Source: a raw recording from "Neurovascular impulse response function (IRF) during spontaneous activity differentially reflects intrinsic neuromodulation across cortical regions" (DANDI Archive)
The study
The authors use widefield imaging of dorsal cortex in awake, head-fixed mice to ask whether the coupling between spontaneous neuronal activity and haemodynamics depends on neuromodulation. Pupil, whisking and body movement track arousal.

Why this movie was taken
It is one of many resting-state recordings, not chosen for its content, so it may be uneventful. Female Thy1-jRGECO1a mouse with EEG electrodes; no stimulus. Windows over both hemispheres, anterior up (picture may be mirrored or rotated). Left: jRGECO1a, population neuronal calcium. Middle: GRAB-NE, norepinephrine. Right: total haemoglobin from reflectance; dilating vessels brighten. Each pixel shows change from its clip median, brighter is more: calcium -6.3 to +10.6% dF/F, GRAB -3.7 to +3.5% dF/F, haemoglobin -2 to +2 uM. The clip is 54 s of a 10 Hz recording, 181 frames 0.3 s apart; in the middle and right panels every other frame is interpolated. Fluorescence was corrected for haemoglobin absorption, but vessel artefacts can remain; motion and bleaching were not corrected. Single cells are not resolved; spatial scale not recorded. Separately recorded pupil diameter goes from 33% of eye diameter at the start to 19-21% from about 22 s (recording median 24).

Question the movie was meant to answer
How do cortical calcium, norepinephrine and blood volume vary in space and time at rest, and how do they relate to one another and to arousal?

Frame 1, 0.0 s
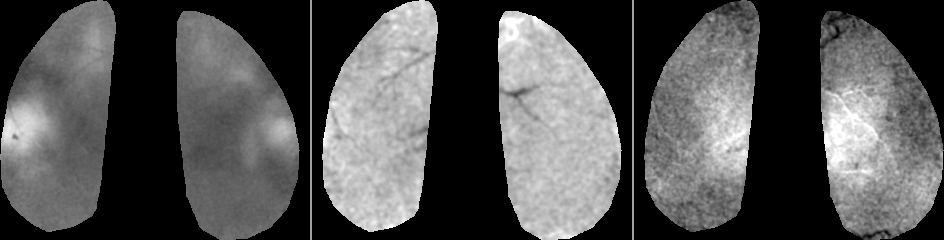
Three coupled systems share this cortex. Excitatory neurons, mostly pyramidal cells in Thy1 lines, report population calcium through jRGECO1a. Locus coeruleus axons, which spread across the cortex, release the norepinephrine sensed by GRAB-NE. Pial and parenchymal vessels set total haemoglobin, a proxy for blood volume. In other work, local activity dilates arterioles within about a second or two, while norepinephrine rises with arousal and can favour constriction. With no stimulus given, the recording asks how these influences combine as arousal drifts.

The mouse begins relatively aroused, its pupil at 33% of eye diameter against a median of 24%. Neurons in a lateral patch of each hemisphere are strongly co-active, more so in one, while most of the cortex sits near or below its median. The location suggests lateral somatosensory, perhaps whisker, cortex. Recorded whisking and body movement are only at their medians in these first two seconds, so the burst is probably internally generated rather than driven by movement. Norepinephrine is above its median almost everywhere, fitting arousal and diffuse release, although uncorrected bleaching could inflate early values; the dark branches are probably residual vessel absorption. Blood volume is instead high in medial cortex, with bright branching vessels that are probably dilated, and low anteriorly and laterally. It therefore does not match the current calcium pattern, perhaps because it reflects earlier activity or regional vascular tone.

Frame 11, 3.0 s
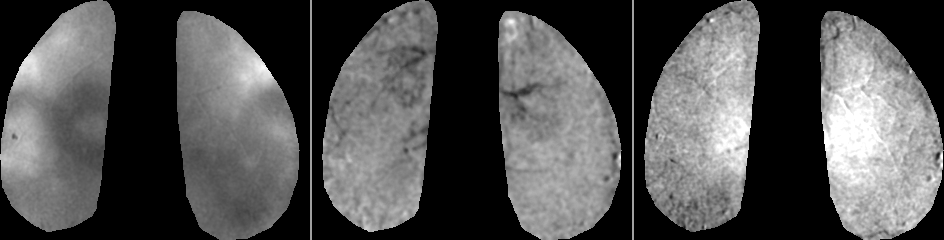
Cortical excitatory neurons pass activity between regions within a second, while norepinephrine falls first and blood volume rises after it. The lateral patches peak together in both hemispheres near 0.6 s and fade by 1.5 s. Calcium then rises diffusely across medial cortex at about 2.1 s, and by 3.0 s a new pair of patches is active anterolaterally, perhaps in face or forelimb sensorimotor cortex. Such mirrored activity suggests callosal coupling or shared subcortical drive; spontaneous activity in mouse cortex is known to be largely bilateral (PMC6510533).

GRAB-NE drops almost everywhere by about 1.7% dF/F between 0.6 and 1.8 s, as expected if locus coeruleus firing has slackened and released norepinephrine is being cleared. Bleaching is an unlikely explanation for so fast a fall. Blood volume has risen by only about 0.1 uM by then, so incompletely corrected haemoglobin absorption can explain little of it, although the dark vessel branches deepen later as blood arrives.

Haemoglobin makes its main rise after 1.8 s, medially and into lateral cortex that was low. A delayed response to the lateral calcium burst would fit there, but the breadth of the rise, and its coming after the norepinephrine fall, suggest that waning noradrenergic constriction may also help vessels dilate.

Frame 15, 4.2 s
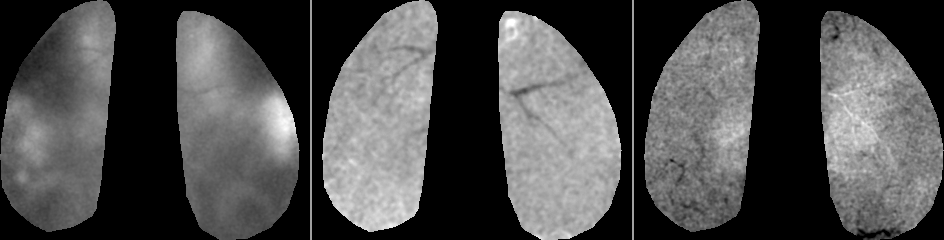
Excitatory neurons hand activity between sensorimotor areas in brief, paired bursts. The anterolateral patches fade by 3.3 s, then reignite more strongly in both hemispheres at 3.6 s, each with a compact focus that is faintly visible before and after the peak. Such mirrored foci may be body-part representations, recruited through callosal or shared thalamic input. By 3.9 s activity shifts to lateral and medial frontal cortex, and at 4.2 s anterolateral calcium is below its median while one hemisphere's lateral patch stays much stronger. Bilateral coupling is therefore incomplete.

GRAB-NE stops falling and recovers diffusely, regaining about half of its earlier loss by 4.2 s, perhaps from renewed locus coeruleus firing. Blood volume meanwhile drops broadly, keeping a medial maximum. Noradrenergic constriction could contribute, but so could passive relaxation after the earlier dilation, and less haemoglobin absorption could itself lift GRAB-NE. The newest calcium bursts have no matching blood-volume rise yet, as expected if vessels respond a second or more later.

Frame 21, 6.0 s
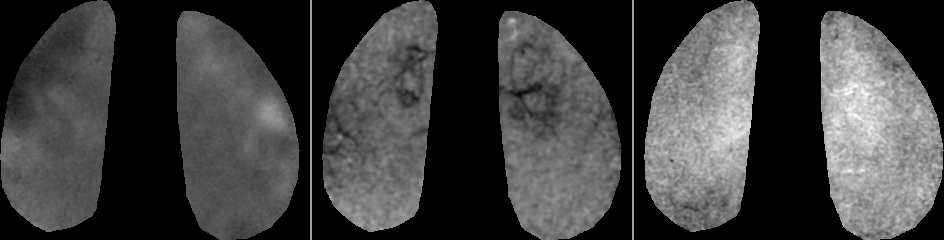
Excitatory neurons in the lateral patches fire their strongest shared burst so far, then fall quiet. The patch that led at 4.2 s fades while its counterpart stays active. At 4.8 s both flare together with medial frontal cortex, so coupling between hemispheres waxes and wanes within a second. Activity then shifts to anterolateral foci at 5.1 s. By 5.4 s the lateral patches are below median, probably from recruited inhibition or after-hyperpolarisation. One patch weakly reactivates at 6.0 s.

Vessels dilate from about 5.1 s, and blood volume is high across most of both hemispheres by 6.0 s. The delay fits neurovascular coupling to the recent bursts, but the rise is much broader than the lateral foci, so shared vascular tone probably contributes.

GRAB-NE stays high until 5.4 s, then drops diffusely by about 2% dF/F within 0.6 s. Dilation therefore starts first, which weakens waning noradrenergic constriction as its trigger. Blood volume gains only about 0.1 uM during that drop, so residual haemoglobin absorption can account for little of it. Rapid clearance after release stops remains possible, and recorded body movement, about twice its median in this interval, makes motion another candidate. Medial petal-like sites darken most, in each hemisphere.

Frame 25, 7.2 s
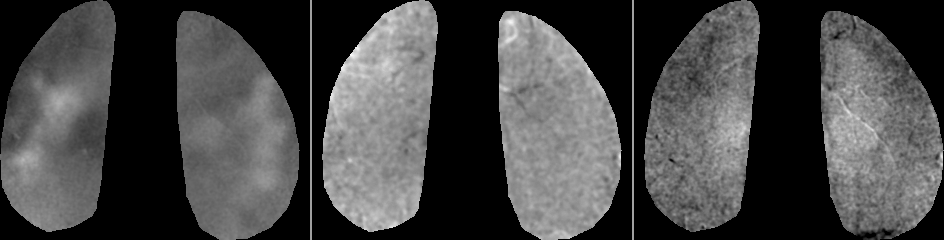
Excitatory neurons keep passing activity through lateral cortex, but the hemispheres now partly uncouple. The single lateral patch of 6.0 s gives way to a posterolateral one, and by 6.6 s both hemispheres are active posterolaterally. At 6.9 s one hemisphere lights up at two anterolateral sites while most of the other's anterior and lateral cortex drops below its earlier level, sparing a small posterior focus. By 7.2 s an oblique band links active sites in the first hemisphere, and the second recovers broadly but weakly. Unequal callosal drive or recruited inhibition could explain this.

Blood volume falls from 6.3 s, mostly anteriorly and laterally, while medial cortex and one long vessel, perhaps a dilated artery, stay high. GRAB-NE rises diffusely over the same second. Renewed norepinephrine release could be constricting vessels, but the near-simultaneous, opposite changes and the fading dark branches also fit reduced haemoglobin absorption. The new calcium bursts have no local blood-volume rise yet.

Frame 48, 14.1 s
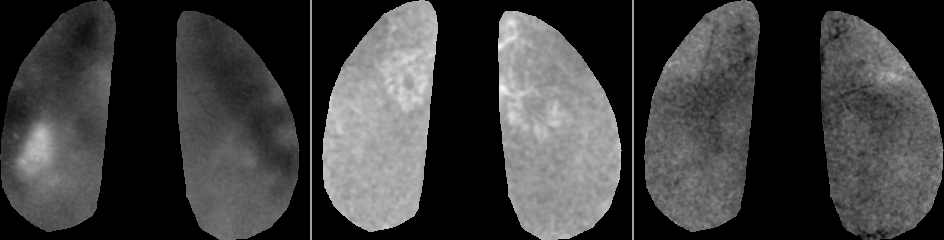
Excitatory neurons in anterolateral cortex now give the clearest local neurovascular match so far. A strong bilateral lateral burst at 7.5 s breaks up, and at 8.4 s activity is concentrated in one hemisphere's lateral patch while anterolateral cortex is suppressed on both sides. By 9.6 s weak anterolateral foci appear bilaterally, and from 9.9 to 11.1 s both sides are strongly active while lateral cortex behind them falls quiet, probably through recruited inhibition.

Blood volume, low anterolaterally through 9.6 s, first rises across the whole cortex, peaking near 10.2 s and draining elsewhere by 10.8 s. It keeps climbing anterolaterally around bright branching vessels until 12.0 s, after calcium has faded. Local activity therefore probably dilates those vessels about a second later, on top of a shared change in tone. By 14.1 s most blood volume has drained, though one anterolateral vessel region stays high.

GRAB-NE mirrors this: high frontally at 8.4-9.6 s, low anterolaterally at 11.7 s, then recovering. Norepinephrine may constrict vessels, but the matching locations leave room for haemoglobin residue. The medial rosettes that brighten by 14.1 s have no counterpart in local blood volume, so they are probably sites where the sensor signal is strong.

Anterolateral and lateral margins burst again on both sides at 13.8 s. One hemisphere's posterolateral focus then remains active alone at 14.1 s, showing that interhemispheric coupling is intermittent.

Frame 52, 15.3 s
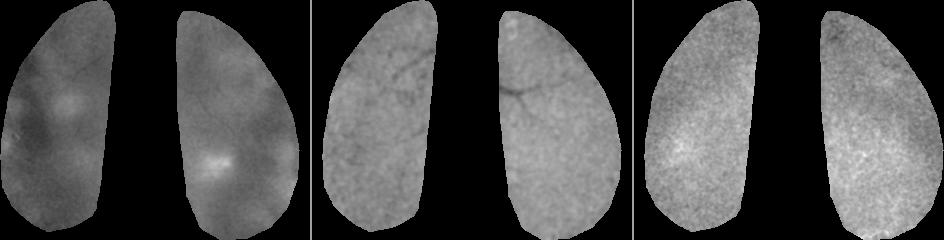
Excitatory neurons in the lateral patch that reignited alone recruit the opposite hemisphere within 0.3 s. At 14.4 s the first side's burst is large and intense, its counterpart smaller, and medial foci join in. So the one-sided activity at 14.1 s was at least partly a lead, not full uncoupling. By 14.7 s both patches are quiet, and at 15.0 s the first falls into a trough while posteromedial foci light up, strongest in the other hemisphere. Recruited inhibition or after-hyperpolarisation could explain the trough.

Blood volume begins rising at the first lateral patch by 14.7 s, is clear in both lateral areas at 15.0 s, then broadens across posterior cortex by 15.3 s. This is another good local neurovascular match, with interpolation blurring its onset.

Averaged over the cortex, blood volume gains about 0.9 uM from 14.4 to 15.0 s, yet GRAB-NE barely changes, so haemoglobin absorption does not simply set the norepinephrine signal. Its vessel branches do darken as blood returns, fitting residue along large vessels, and the medial rosettes fade. Sharp vessel edges at 14.4 s suggest brief brain motion, and recorded body movement is about twice its median, so a movement may have accompanied the burst.

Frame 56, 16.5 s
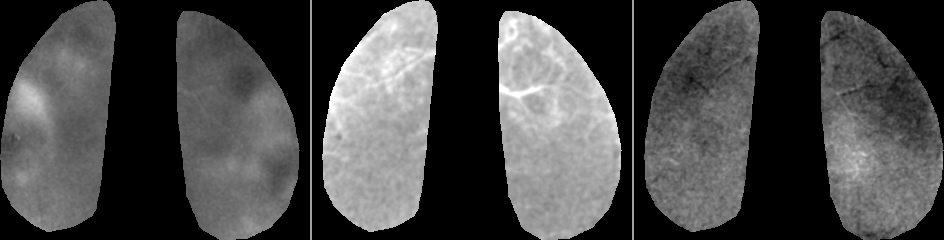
Blood volume now separates into a local response and a wider withdrawal. The posteromedial focus where excitatory neurons were active at 15.0–15.3 s gains blood by 15.6 s, around bright branching vessels. It stays high as the rest of the cortex drains, most steeply anteriorly and laterally, through 16.5 s. The matching site and short delay make local neurovascular dilation likely there.

Anterolateral calcium falls in both hemispheres at 15.9 s, but blood is already leaving by then, so reduced local activity is unlikely to be the whole cause. GRAB-NE rises from 15.9 s, strongest anteriorly where blood falls most. Norepinephrine release may therefore be constricting those vessels, but the brightened branches, faintly present in the calcium signal too, show that haemoglobin residue contributes, and brief motion may sharpen vessel edges.

Meanwhile neurons in one lateral area fire at 15.9 s, drop into a trough at 16.2 s and reignite farther forward at 16.5 s, while the other hemisphere responds only weakly.

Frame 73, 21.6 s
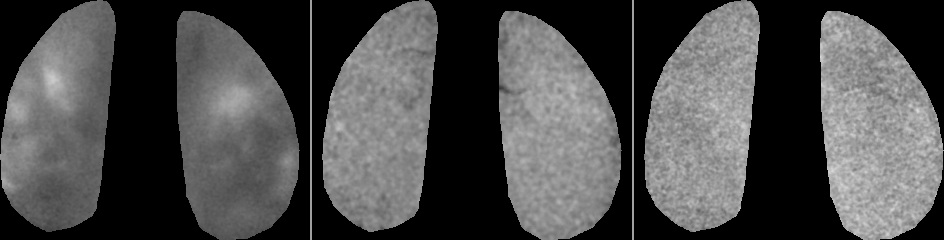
Vascular tone now swings across both hemispheres together, largely independent of which neurons are firing. Blood volume is low at 17.4 s as the posteromedial focus drains, partly recovers at 18.3 s, reaches its deepest trough so far at 19.8 s, then refills almost uniformly by 21.6 s. At 19.8 s paired anterolateral foci are active where blood is nearly lowest, so local silence cannot explain the trough. The refilling may include a delayed response to strong lateral bursts at 20.1 s in one hemisphere and 20.4 s in the other, but its breadth points to shared tone.

GRAB-NE mirrors each swing, high at 17.4 and 19.8 s and low between. Norepinephrine pulses could be constricting vessels, and haemoglobin residue could add to the contrast. The medial rosettes brighten with each peak although local blood volume shows no matching pattern there. Relief-like vessel edges at 19.8 s indicate motion. The peak at 19.8 s is as high as any at the start, although the pupil has narrowed from 33% to 22% of eye diameter, so GRAB-NE is not following the slow decline in arousal.

Excitatory neurons alternate between areas: paired lateral bursts at 17.4 s give way to anterior suppression at 17.7 s and lateral troughs at 18.3 s, and broader anterolateral foci are active bilaterally at 21.6 s.

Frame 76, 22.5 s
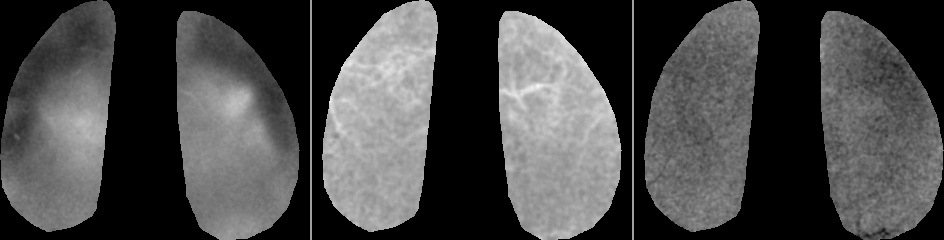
Excitatory neurons switch from scattered foci to a broad, nearly mirrored division of the cortex. The anterolateral foci persist while one lateral area briefly fires at 21.9–22.2 s and the other hemisphere's lateral cortex turns quiet. By 22.5 s the anterior and lateral margins of both hemispheres are strongly suppressed while medial and posterior neurons become active together. A coordinated silent phase along the margins, from withdrawn thalamic or callosal drive or recruited inhibition, would fit; low arousal may favour such synchrony, but that is a guess.

Blood volume is already falling across both hemispheres at 21.9 s and ends lowest anterolaterally, despite the recent foci there. Shared tone, perhaps with reduced local drive, outweighs any delayed dilation.

GRAB-NE rises, most anteriorly, although the pupil is small. Its sharply brightening vessel branches point to haemoglobin residue or motion, though a brief norepinephrine pulse that constricts vessels remains possible.

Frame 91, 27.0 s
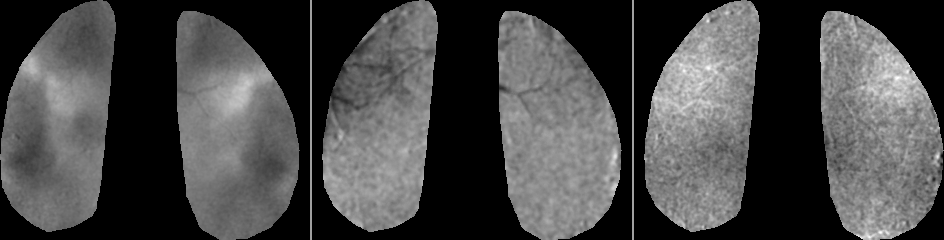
Excitatory neurons run a full burst-and-silence cycle that passes from lateral to anterolateral cortex. The broad medial activity of 22.5 s is gone by 23.4 s, leaving small lateral foci. By 24.6 s anterolateral cortex is suppressed on both sides while one lateral margin ignites, and by 25.5 s that patch fires intensely with a smaller counterpart opposite. At 25.8 s anterolateral neurons take over in both hemispheres with the strongest burst there so far, while lateral cortex behind falls quiet; one side is still intense at 26.1 s. By 26.4 s both lateral areas are in troughs, again suggesting recruited inhibition or after-hyperpolarisation, and one lateral patch reignites at 26.7 s.

Blood volume is lowest near 24.6 s, starts recovering by 25.5 s, then rises sharply anterolaterally from 26.4 to 27.0 s around bright branching vessels. That follows the 25.8 s anterolateral burst by about a second, so local neurovascular dilation is likely, with shared tone perhaps adding to it.

GRAB-NE does the reverse, high frontally at 24.0 s and low anterolaterally with dark branches at 27.0 s. The overlap with filling vessels suggests some haemoglobin residue, but norepinephrine clearance could contribute and its share is not separable here.

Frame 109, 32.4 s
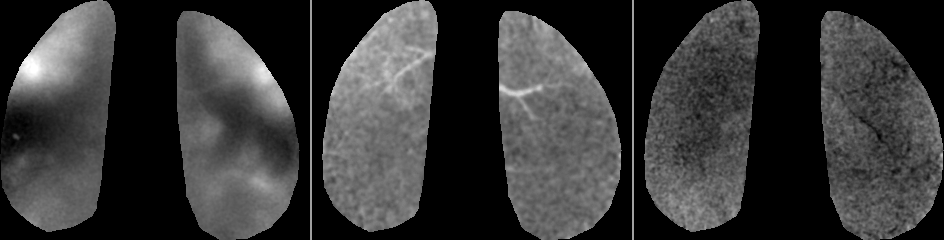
Excitatory neurons move through anterolateral and lateral bursts, medial spread and prolonged lateral silence while arousal stays low. Anterolateral neurons fire strongly on both sides at 27.6 s, weaker lateral foci follow at 27.9 s, the hemispheres differ at 28.8 s, and both lateral patches burst strongly from 29.4 to 30.0 s. At 30.3 s most of the cortex falls briefly quiet. By 30.6 s activity is medial and posterior and the margins are suppressed, resembling 22.5 s. The more active lateral area is still in a deep trough at 32.4 s, when anterolateral neurons fire intensely on both sides. Withdrawn thalamic drive or sustained inhibition could maintain that trough.

Blood volume, high at 27.9 s, drains from medial and posterior cortex by 28.8 s. By 30.6 s it is relatively high laterally, clearest in one hemisphere, fitting a local response to the burst. A broad refill near 31.2-31.5 s could follow the medial activity or shared tone, but it collapses by 32.4 s, too soon to reflect the anterolateral burst.

GRAB-NE drops at 27.6 s and then stays mostly below its median. At 32.4 s, when blood volume is as low as at 16.8 s, it is about 2% dF/F lower than it was then, so haemoglobin residue cannot explain the shift. The pupil had already been small for some seconds, whereas noradrenergic axons usually lead the pupil by about a second (PMC5105162), so arousal is not an obvious cause either. Norepinephrine decline, a local baseline change or bleaching could contribute. Medial vessel branches brighten at 32.4 s as blood falls, fitting residue along those vessels.

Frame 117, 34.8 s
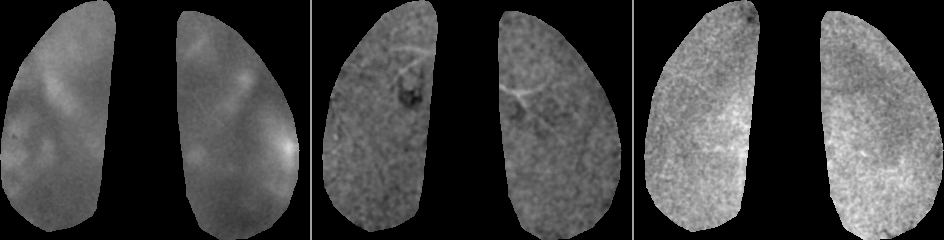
Blood volume now refills in an order that largely follows the preceding calcium bursts. Excitatory neurons in anterolateral cortex stop firing after 32.4 s and fall into a deep bilateral trough by 33.3 s, yet blood there has begun to rise by 33.3–33.6 s while medial cortex stays low, a plausible one-second neurovascular delay. One hemisphere's posterolateral patch fires at 33.3 s and gains blood by 33.9 s. Posteromedial neurons opposite are active at 33.6 s, and blood is high there by 34.5–34.8 s. The final rise covers most of the cortex, so shared tone probably adds to it.

The trough is brief: anterolateral neurons reignite bilaterally at 34.5 s, then mirrored oblique bands and a one-sided lateral focus remain, consistent with rebound from inhibition.

GRAB-NE falls diffusely as blood rises, so clearance and haemoglobin residue remain inseparable. Its medial branches brighten again despite high blood volume, so branch brightness is not simple haemoglobin residue; motion probably contributes. The dark spots beside them occupy the same medial sites as the bright rosettes of 14.1 s. Fixed patches of tissue therefore exaggerate the GRAB-NE change in both directions, perhaps because they express more sensor.

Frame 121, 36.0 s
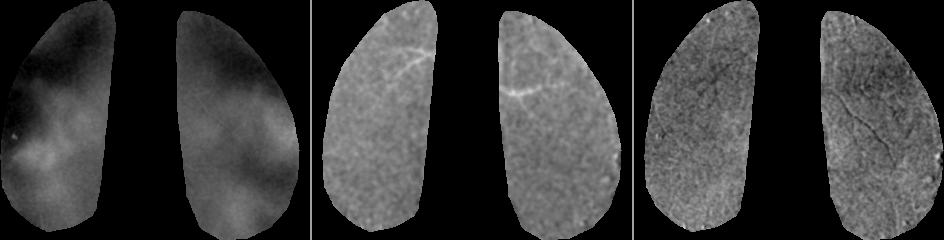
Excitatory neurons fall into another margin-wide silent phase, and blood leaves anterior cortex at about the same time. The oblique bands dissolve by 35.1 s. By 35.4 s anterolateral neurons are going quiet in both hemispheres, while lateral margins behind them stay active. In the more strongly suppressed hemisphere, activity shifts from the margin inward by 35.7 s, and the margin is deeply silent at 36.0 s. That sequence suggests a spreading burst trailed by recruited inhibition or after-hyperpolarisation, alongside withdrawn thalamic or callosal drive.

Blood volume drops anteriorly by 35.4 s, along dark vessel branches, and medially only by 36.0 s. The anterior drop accompanies the calcium trough without the usual delay, so silence alone probably did not cause it. The 34.5 s anterolateral reactivation is followed by no more than the modest anterior gain shared with the rest of the cortex at 34.8 s.

GRAB-NE rises diffusely as blood drains. Norepinephrine could be constricting vessels, but haemoglobin residue remains possible. Its medial branches stay bright throughout this blood-volume swing, further evidence that they are not simple residue; sharp vessel edges suggest motion.

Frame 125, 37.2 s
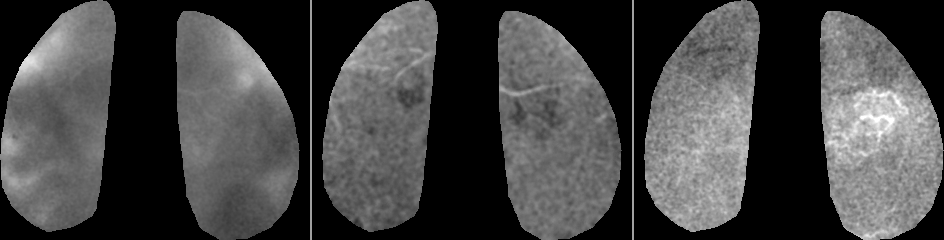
Excitatory neurons rebound from the silent phase in a back-to-front order. The lateral margin that was deeply silent at 36.0 s is active by 36.3 s, together with central patches in both hemispheres, while anterolateral cortex stays suppressed. The central patches persist at 36.6 s beside small posterolateral foci, then fade as anterolateral neurons ignite at one margin by 36.9 s and on both sides by 37.2 s. Release from inhibition or returning thalamic drive could produce this sequence.

Blood returns to central and posterior cortex by 36.6 s but stays low anteriorly, where neurons were silent longest. Branching vessels then brighten over one central patch by 37.2 s, within about a second of its activity, so local neurovascular dilation is likely. The opposite patch gains blood only diffusely, so vascular gain may differ between sides.

GRAB-NE falls broadly, with darker medial spots in both hemispheres at the same sites as the earlier rosettes. These overlap the bright vessels only partly on one side and not on the other, so blood filling at the spots does not explain them; sites of stronger sensor signal exaggerating a shared fall would fit.

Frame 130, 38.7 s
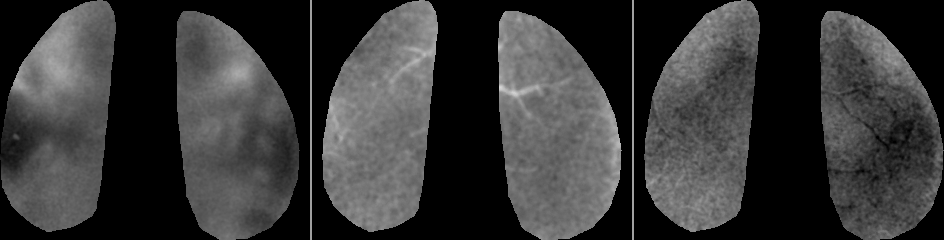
Blood now drains from lateral and medial cortex while excitatory neurons keep firing anterolaterally. The branching vessels that dilated over one central patch fade from 37.5 s and are gone by 38.4 s. Nearby straighter vessels begin darkening before that fade is complete, so the two sets appear distinct, perhaps dilating arterioles beside constricting or emptying vessels. By 38.7 s that hemisphere's lateral cortex is deeply depleted, after calcium had fallen there at 37.5 s; reduced local drive may deepen a wider tone change.

Anterolateral neurons remain active through 37.8 s, shrink to small foci at 38.1 s, then burst intensely on both sides at 38.4 s as lateral neurons behind fall silent, probably through recruited inhibition. Blood was still falling anterolaterally at 38.4 s and turns upward by 38.7 s. That last blood-volume frame is interpolated, so the onset is uncertain, and either the earlier activity or the start of a response to this burst could explain it.

GRAB-NE rises diffusely and its dark spots fade. Norepinephrine could be constricting vessels, but haemoglobin residue remains possible.

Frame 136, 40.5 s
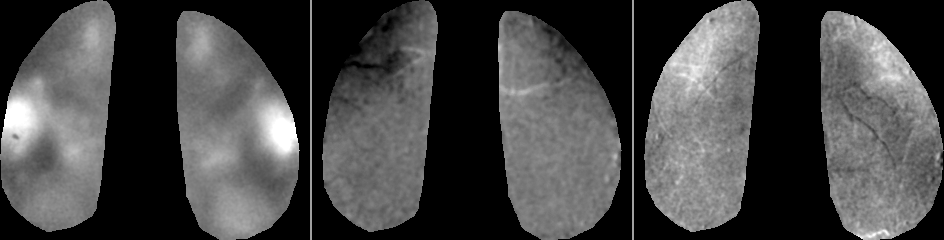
Excitatory neurons now alternate rapidly between anterolateral cortex and the areas behind it. Anterolateral foci fire on both sides at 39.0, 39.6 and 40.2 s. Between them, a posterolateral pair fires at 39.3 s (stronger in one hemisphere), then lateral patches at 39.9 s, and more intensely at 40.5 s, with small medial frontal foci. Each group largely quiets as the other fires, suggesting reciprocal inhibition or alternating thalamic drive. Frames 0.3 s apart could alias a faster rhythm, so the true period is uncertain.

Blood volume rises anteriorly and anterolaterally from 39.0 s and stays high around bright branching vessels through 40.2 s. Beginning within about a second of the 38.4 s burst and sustained by repeated firing, this is probably local neurovascular dilation. The depleted lateral cortex refills more slowly, its straight vessels still dark.

GRAB-NE drops sharply anteriorly, with dark branches, but changes little posteriorly. Such a confined fall is more likely haemoglobin residue or motion than a global fall in locus coeruleus output, though local clearance remains possible.

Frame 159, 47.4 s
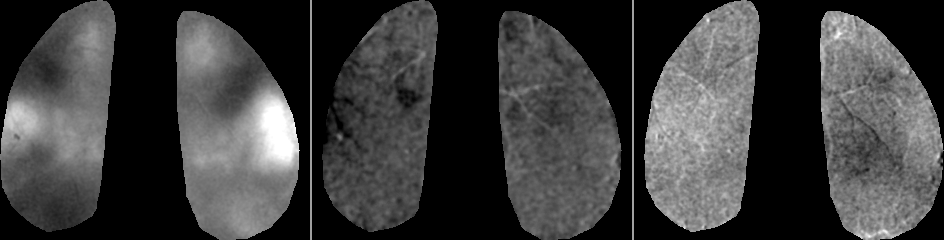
Excitatory neurons in the lateral patches fire repeatedly through 43.8 s, then anterolateral cortex takes over. At 42.9 s lateral and compact anterolateral foci are active together, so the alternation I described at 40.5 s is not strict. By 45.0 s anterolateral neurons fire broadly while lateral and posterolateral cortex is silent. The site of the earlier compact focus is now a quiet hole within that activity in each hemisphere, suggesting after-hyperpolarisation or local inhibition. Anterolateral silence follows at 46.2 s with central patches active. One lateral patch reignites alone at 46.5 s, and by 47.4 s both are active, the other now much stronger.

Blood refills the depleted lateral cortex by 41.7 s around bright branching vessels, and one lateral margin stays high through 43.8 s, matching the stronger repeated firing there. Medial and posterior cortex drains by 45.0 s. Blood is relatively high anteriorly at 46.2 s, a plausible delayed response, before one hemisphere refills by 47.4 s while the other's medial cortex stays low.

GRAB-NE is low near 42.0 and at 43.8 s and high at 45.0 s, opposite to blood. At 47.4 s the relation fails: GRAB-NE has dropped by about 0.8% dF/F since 46.8-46.2 s while mean blood volume has not risen, and it is low even where blood is low. Haemoglobin residue therefore cannot explain that fall; norepinephrine clearance or another shared signal change may.

